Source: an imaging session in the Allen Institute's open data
# One picture, many sets of cells: a column of visual cortex in a mouse that stopped playing

A photograph flashes six times, and the same neurons in a mouse's primary visual cortex answer each time. On the seventh flash many fall silent and other neurons take over. Nothing on the screen has changed.

Such handovers, usually partial, ran through the whole of this session. They were orderly: a single hidden quantity, which crept while the mouse sat still and jumped when it fidgeted, predicted which cells would represent each picture. My best guess is that this quantity is the direction of gaze, although no eye record is available to test it. The circuit also treated a handover differently from a real change of picture. Cells recruited by a new picture gave a large extra response, whereas cells recruited under the same picture gave a small one.

## The circuit and the experiment

Primary visual cortex holds a map of the retina, and each of its neurons responds to particular features in a small part of the visual field. In the textbook circuit, signals from the thalamus arrive mainly in layer 4, pass up to layers 2 and 3, and descend to layer 5. Layer 1, at the surface, contains a thin scatter of inhibitory cells.

The mouse, a female of about 17 weeks, carried a fast calcium indicator confined largely to cell bodies and expressed across neuron types. The recording therefore mixes excitatory and inhibitory cells without telling them apart. It followed 2,667 cells, about 9.5 times a second, in eight planes stacked from 42 to 327 µm deep in a column 400 µm wide. Response sizes below are percentage increases in a cell's fluorescence.

For an hour the head-fixed mouse watched eight natural pictures. One picture flashed repeatedly, for 250 ms every 750 ms, until another replaced it, and a prompt lick at the change earned water. About 4% of flashes were left out. Five minutes of grey screen came before and after, and ten showings of a 30-second film ended the session. In this protocol the pictures are a new set, different from those used in training.

The mouse soon gave up. It caught 15 of 56 changes in the first 12 minutes and 1 of 284 afterwards, and it ran for only about 5% of the hour. Its cortex kept working. Of all cells, 77% responded to at least one picture, and 707 responded strongly, by more than 20%. The population identified the picture on 99.8% of single held-out flashes. What follows describes vision in a mostly idle animal, and every measurement comes from this one session.

## 1. Each picture is represented by a continuum of cell groups

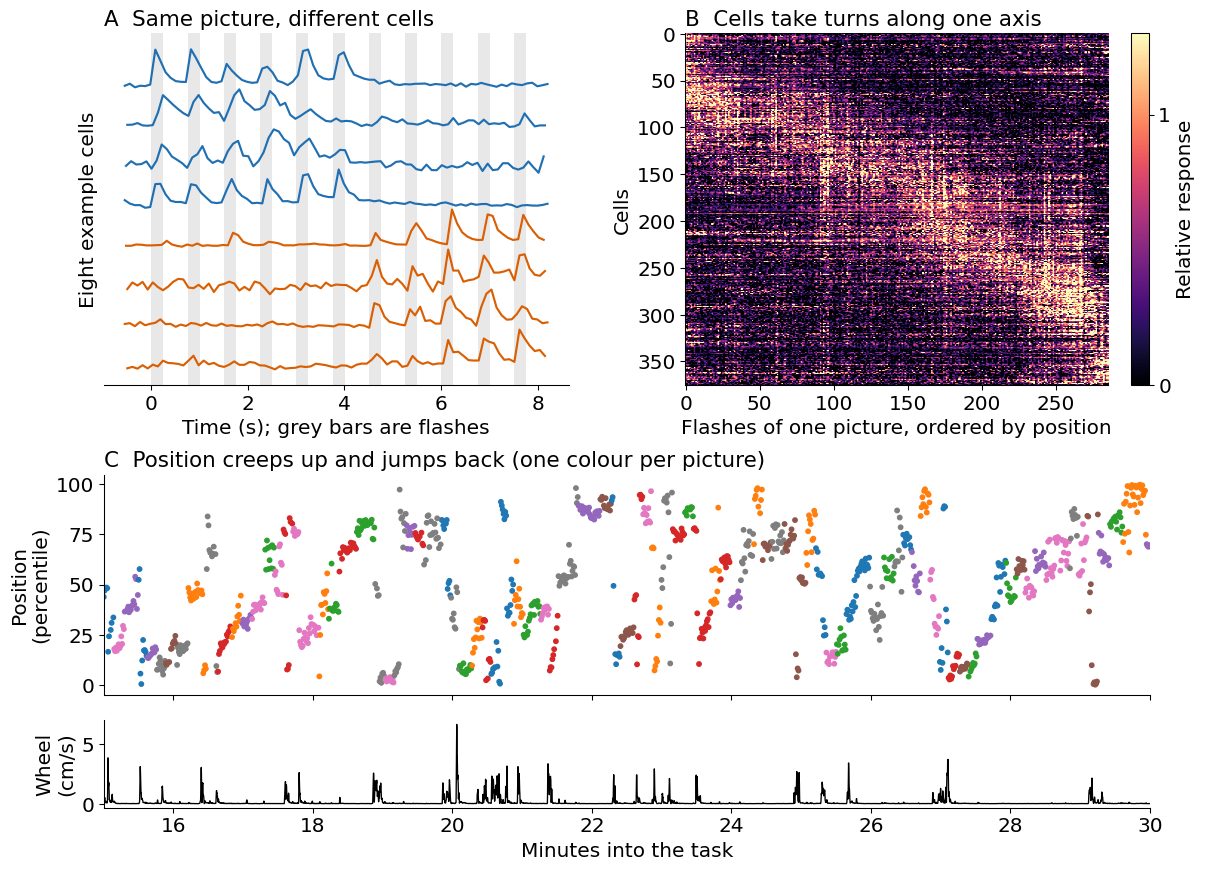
The responses to any one picture did not scatter around a single typical pattern. They lay mainly along a line, with cells switching on and off in turn from one end to the other (panel B above; panel A shows a particularly clear handover). I will call a flash's place on that line its *position*, expressed as a percentile, with an arbitrary choice of which end is up. Position is inferred from the neurons themselves, but it belongs to the whole column. Two separate sets of imaging planes gave nearly the same value, flash by flash (correlation 0.96). In panel B, one set orders the flashes and the other supplies the cells.

Position also outlasted the picture. Across the 345 changes, the position under the old picture predicted the position under the new one with a correlation of 0.77, against at most 0.26 in shuffled data. The two pictures drove largely different cells, so something common to all eight pictures was steering them.

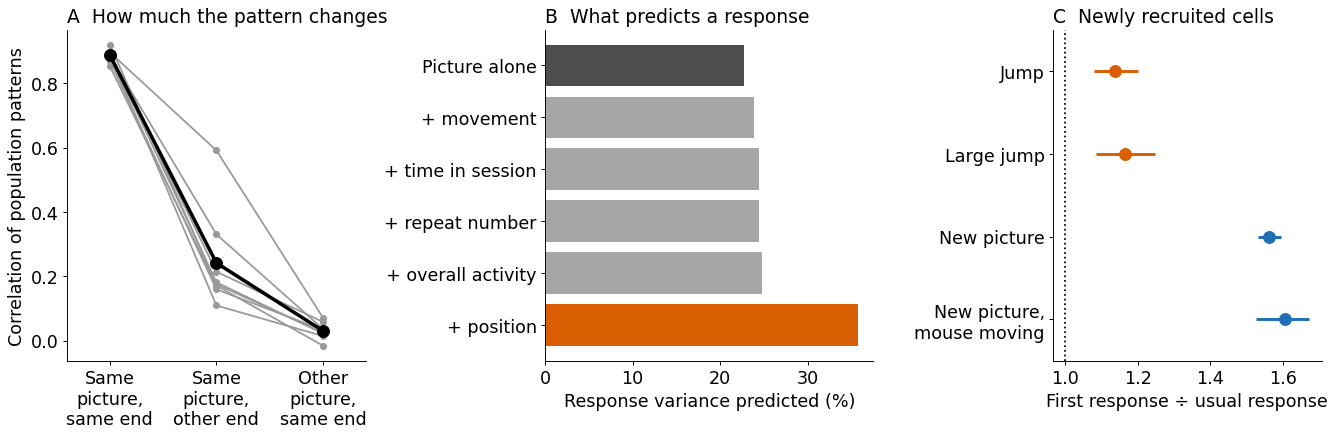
The effect was large (panel A above). Separate presentations of a picture at the same end of the range, meaning the lowest or highest fifth, evoked average patterns that correlated at 0.89. Presentations at opposite ends correlated at only 0.24 on average, or about 0.1 to 0.6 depending on the picture. Different pictures correlated at 0.03. A strongly responding cell kept its favourite picture 77% of the time when retested at the same end, but only 32% of the time at the other end. A readout of picture identity trained at one end was at least 99% correct there. At the other it fell to 55% or 83%, depending on the direction of transfer, still well above the chance level of one in eight.

A cell's favourite picture thus depended on position. The simplest mechanism is that the picture moved on the retina, bringing different edges and patches into each cell's small field of view.

## 2. The hidden position moves like an eye

Position followed a sawtooth. While the mouse sat still it crept upward, rising in 109 of 154 motionless runs of a single picture. In the lower half of the range it rose in 48 of 54 runs, typically by 0.7 percentile points a second. Near the top it levelled off.

It also made 177 jumps of more than 20 points between consecutive flashes of the same picture. The running wheel moved during 81% of the jumps, but during only 23% of such flash pairs overall. Downward jumps rarely happened without movement (2 of 104). Upward jumps often did (32 of 73).

Other work shows that head-fixed mice make rapid, mostly horizontal eye movements of 10 to 20 degrees, and that these accompany attempts to turn the head (Meyer et al., 2020, Current Biology; Zahler et al., 2021, eLife). That would give a single axis and jumps tied to fidgets. The creep could be the eye easing back towards rest.

Three rival explanations fit less well.

Arousal also rises abruptly with movement and then decays. Yet the population's mean response was nearly flat across the range, between 4.7% and 5.5%. Position did depend on behaviour, but not as a scale of arousal should. Fidgets favoured the lower end, whereas both long stillness and sustained running favoured the upper: about 80% of flashes during such running lay in the top two-fifths. A cell that gained response to one picture was no more likely to gain response to another (correlation −0.02). Indeed, 62% of the strong responders clearly gained for one picture while losing for another.

Slow drift contributed a little, since position tended to be higher late in the hour (correlation 0.35). But the same patterns left and returned many times, and position lost most of its memory within 20 seconds.

The tissue did shift when the mouse moved, visibly dimming some cells at the edge of the field. However, a cell's resting brightness typically differed by less than 1% between the two ends. With the mouse still and the tissue in its resting place, opposite ends remained just as unlike each other (0.22, against 0.83 at the same end).

One test was disappointing. A gaze shift should slide the activity pattern across the cortical map. The pattern moved by only about 16 µm from end to end, just beyond chance, and its direction varied among pictures. Gaze remains my best guess, and a contribution from pupil size or eyelid position cannot be excluded.

## 3. Position creates teams of cells that rise and fall together

Among the strong responders, the identity of the picture predicted 23% of the flash-to-flash variance in held-out responses. Adding position, measured from cells in other planes, raised this to 36%. Adding movement, time in the session, the number of repeats or overall population activity raised it only to 24–25% (panel B of the second figure).

Position also accounted for most of the strong partnerships between these cells. With the picture's average effect removed, 2.2% of pairs in different planes still fluctuated together with a correlation above 0.2. Another 1.7% opposed each other, with a correlation below −0.1. Allowing for position cut the first figure to about 0.7% and the second to under 0.1%. The weak average correlation among all pairs, about 0.03, was untouched.

The column therefore had at least two kinds of shared variability. One was a faint common rise and fall, probably reflecting brain state. The other sorted cells into teams and rivals, which could easily be mistaken for assemblies that excite their own members and inhibit each other. Here the rivals need no inhibition between them. They could simply require views of the picture that never occur together.

## 4. The circuit signals a new picture more than a new set of cells

A change of picture raised the mean response from 4.4% to 9.0%. By the very next flash it was back to 4.5%. The doubling needed no action from the mouse: it was just as large for the 225 changes without licking or movement, and it persisted in the last ten minutes. The 16 detected changes evoked about the same response as missed changes from the early part of the task (10.8% and 9.9%), though so few trials could hide a modest difference.

The usual explanation is adaptation. Repetition weakens the pathways in use, and a new picture recruits fresh ones. Jumps in position offer a natural test, because they also recruit cells that had been quiet. A jump raised the population's response by a factor of only 1.05, but it was also a smaller event. About a fifth of the responding cells were newcomers after a typical jump, against nearly three-fifths after a change of picture.

The fairer comparison is between the newcomers themselves (panel C of the second figure). They gave 1.14 times their usual response to repeats after a jump, compared with 1.56 times after a real change. In estimated spiking the factors were about 1.3 and 1.9, so a jump earned at most about a third of the extra response. The largest jumps did little better than the rest (1.17). Movement did not mask the boost, since real changes during movement gave 1.61.

A cell's own recent activity hardly mattered. After a real change, cells that had been silent for the old picture gave 1.60 times their usual response, and cells that had been responding well to it gave 1.52. Fatigue of the responding cell is therefore unlikely to be the main mechanism.

Two guesses stand out. Adaptation may reside in inputs, or in pooled inhibition, that are shared by overlapping views of one picture and so stay adapted after a shift. Alternatively, a signal accompanying eye movements may discount self-made changes. Mouse visual cortex is known to receive such a signal from the pulvinar nucleus of the thalamus (Miura and Scanziani, 2022, Nature). Either would help an animal to distinguish a changed world from a changed view.

A slower decline ran alongside. The first five flashes of a picture's first appearance averaged 9.4%, against 5.4% for appearances after the twentieth minute. Fading novelty could explain this, but the mouse was losing interest over the same period.

## 5. A fast band lies at 247 µm, and repetition weakens responses most above it

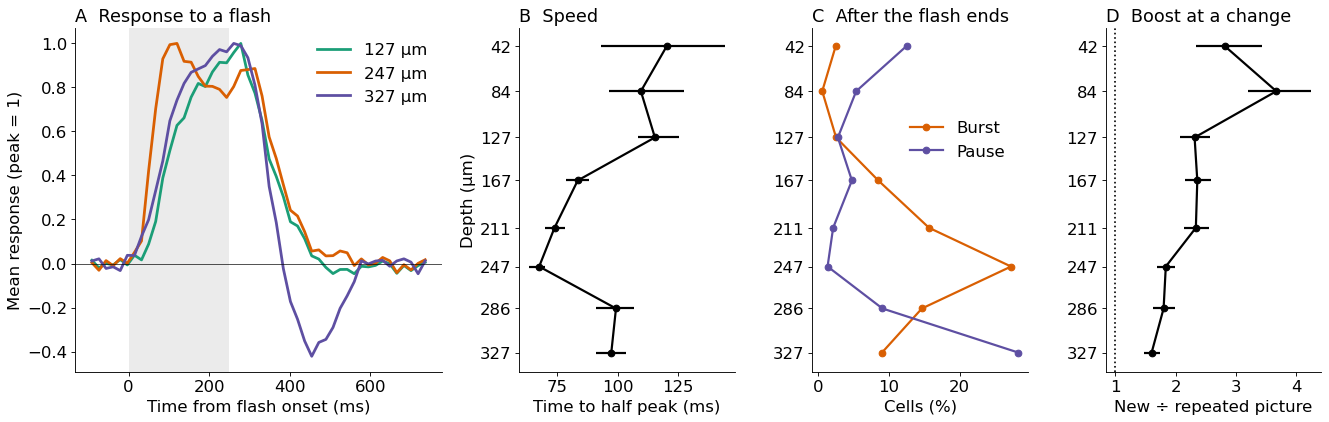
Planes only 40 µm apart had distinct timing. Cells at 247 µm reached half their peak response in a median of 68 ms. Cells at 127 µm, scanned at the same instant, took 115 ms, and those in the two deepest planes took 97–99 ms. These times include the indicator's rise, so the differences mean more than the absolute values.

The fast band also marked the end of a picture. At 247 µm, 27% of cells gave a burst after at least one picture disappeared, compared with 3% at 127 µm. Cells at 327 µm tended to pause instead. There, 28% dipped below their pre-flash level about 200 ms after the picture vanished, compared with 1% in the fast band. The dip was about four times larger in these cells than in the tissue around them.

Early responses to both onset and offset are what direct thalamic input should produce. Cell bodies were also smallest at 211–247 µm and larger again at 327 µm. I suspect that the fast band is layer 4, lying shallower than usual, and that the deepest plane reaches upper layer 5. No anatomical marker confirms this.

The boost for a changed picture followed a different profile. It was 1.6-fold at 327 µm, 1.8-fold in the fast band, about 2.3-fold at 127–211 µm and 3.7-fold at 84 µm. Cells at 84 µm answered a new picture no more strongly than the fast band did (6–7% in both), but answered repeats far less (1.5% against 3.6%). The boost followed depth rather than speed. It was similar in the fastest and slowest cells (2.0-fold and 2.2-fold), and smallest in the slow, deepest plane. It therefore does not simply grow with each synapse crossed. Something particular to the upper layers, perhaps local inhibition or feedback, may filter out repeats.

## 6. One cell in five climbs when the pictures stop

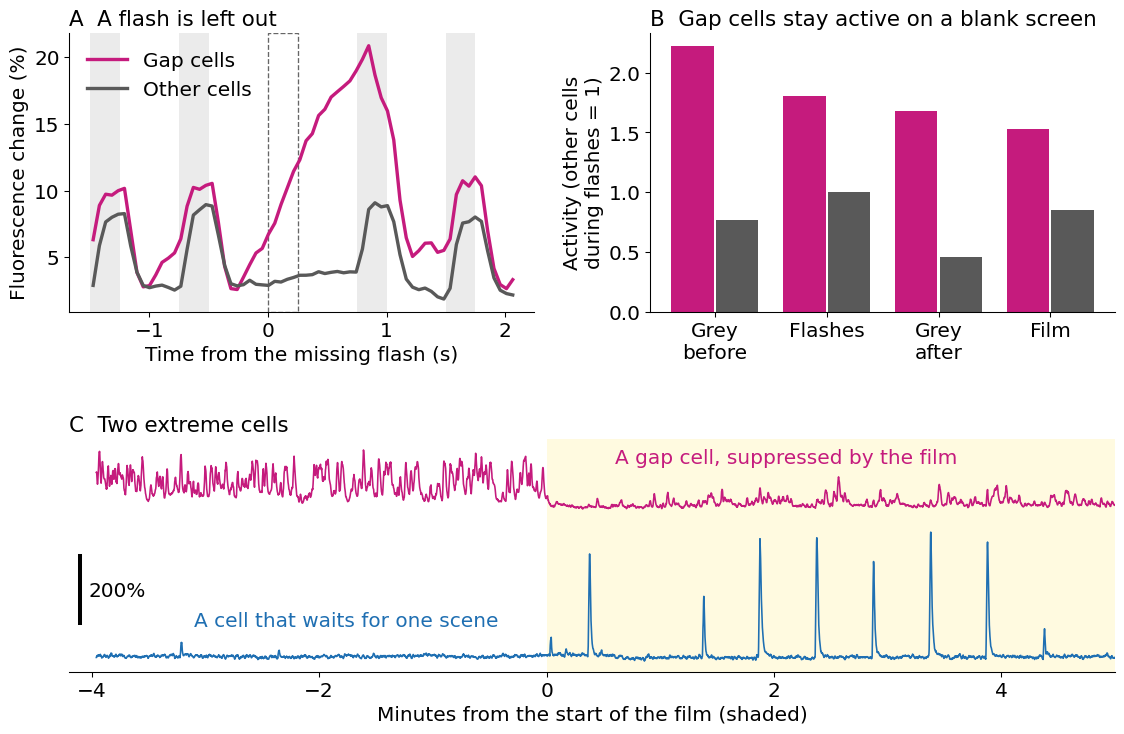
When a flash was left out, 537 cells (20%) climbed through the lengthened gap. Virtually none passed the same test at sham omissions. Cells picked on half of the omissions rose by 13% on the other half, relative to an ordinary interval. These gap cells made up 10% of the population at 127 µm and about 30% in the two deepest planes. Their rise was more than four times that of the surrounding tissue, and it was larger when the mouse was still than when it moved or licked.

They might seem to be reporting a broken expectation, but two observations favour something simpler. Their climb began about 250 ms before the missing flash was due, as it did in ordinary intervals. They also kept roughly their average activity during minutes of grey screen, when there was no rhythm to violate. Other cells quietened, leaving the gap cells about three to four times as active as the rest, compared with 1.8 times during the flashes. They fluctuated together as well, with an average pairwise correlation of 0.07 in ordinary intervals, against 0.03 among the rest.

Most gap cells were also excited by at least one picture, and their trough came just after each flash ended. They included about 70% of the cells that paused at that moment. These are probably spontaneously active cells that are briefly inhibited after each flash and released during an omission. Electrical recordings in this task likewise found ramps that continue straight through omissions (Nitzan and Buzsáki, 2025, Science Advances). Recovery alone is not enough here, however. The climb became nearly twice as steep once the flash was due, and activity overshot to almost three times its grey-screen level. A rebound from inhibition or an added timing signal could supply the excess.

Inhibitory cells that express the peptide VIP are known to ramp in this way, mainly with familiar pictures (Garrett et al., 2020, eLife). The gap cells here appeared with a nominally new set, and they seem too numerous and too deep to be VIP cells alone.

## 7. Suppressed cells, movement cells and two extremists

Outright suppression during a picture was uncommon and mostly deep. At least one picture lowered the fluorescence of 145 cells (5%), comprising 12% of the two deepest planes and 2% of the rest. Only 18 cells were suppressed without being excited by any other picture. Calcium reveals inhibition only in cells that are already active, so these are lower bounds.

The sparse cells at 42 µm, presumably layer 1 interneurons, followed the body. Nineteen of the 40 tracked wheel movement with a correlation above 0.2, compared with 10% of deeper cells. During running, their raw fluorescence rose by 11% while the surrounding tissue changed by about 1%. Averaged over the plane, activity during running was about three times its resting level. Long-range arousal inputs, which are abundant in layer 1, are the likely cause.

Two cells mark the extremes of the column (panel C of the last figure). One, at 127 µm, was active throughout the grey screen and rose in 94% of omissions. When the film began, its calcium signal above its lowest level fell by about 80% and stayed low for five minutes. It behaved like a detector of an empty screen, plausibly held down by inhibition whenever there was contrast to see.

The other, at 84 µm, had no reliable response to any of the eight pictures in an hour. It then responded about 23 seconds into the film on eight of the ten showings, at best by more than 300%. It was not alone in waiting: 14% of the cells unresponsive to the pictures followed the film reliably. In this column, a silent cell could be one whose feature had not yet appeared, or, if the gaze reading is right, one whose feature lay just to the side of where it was looking.

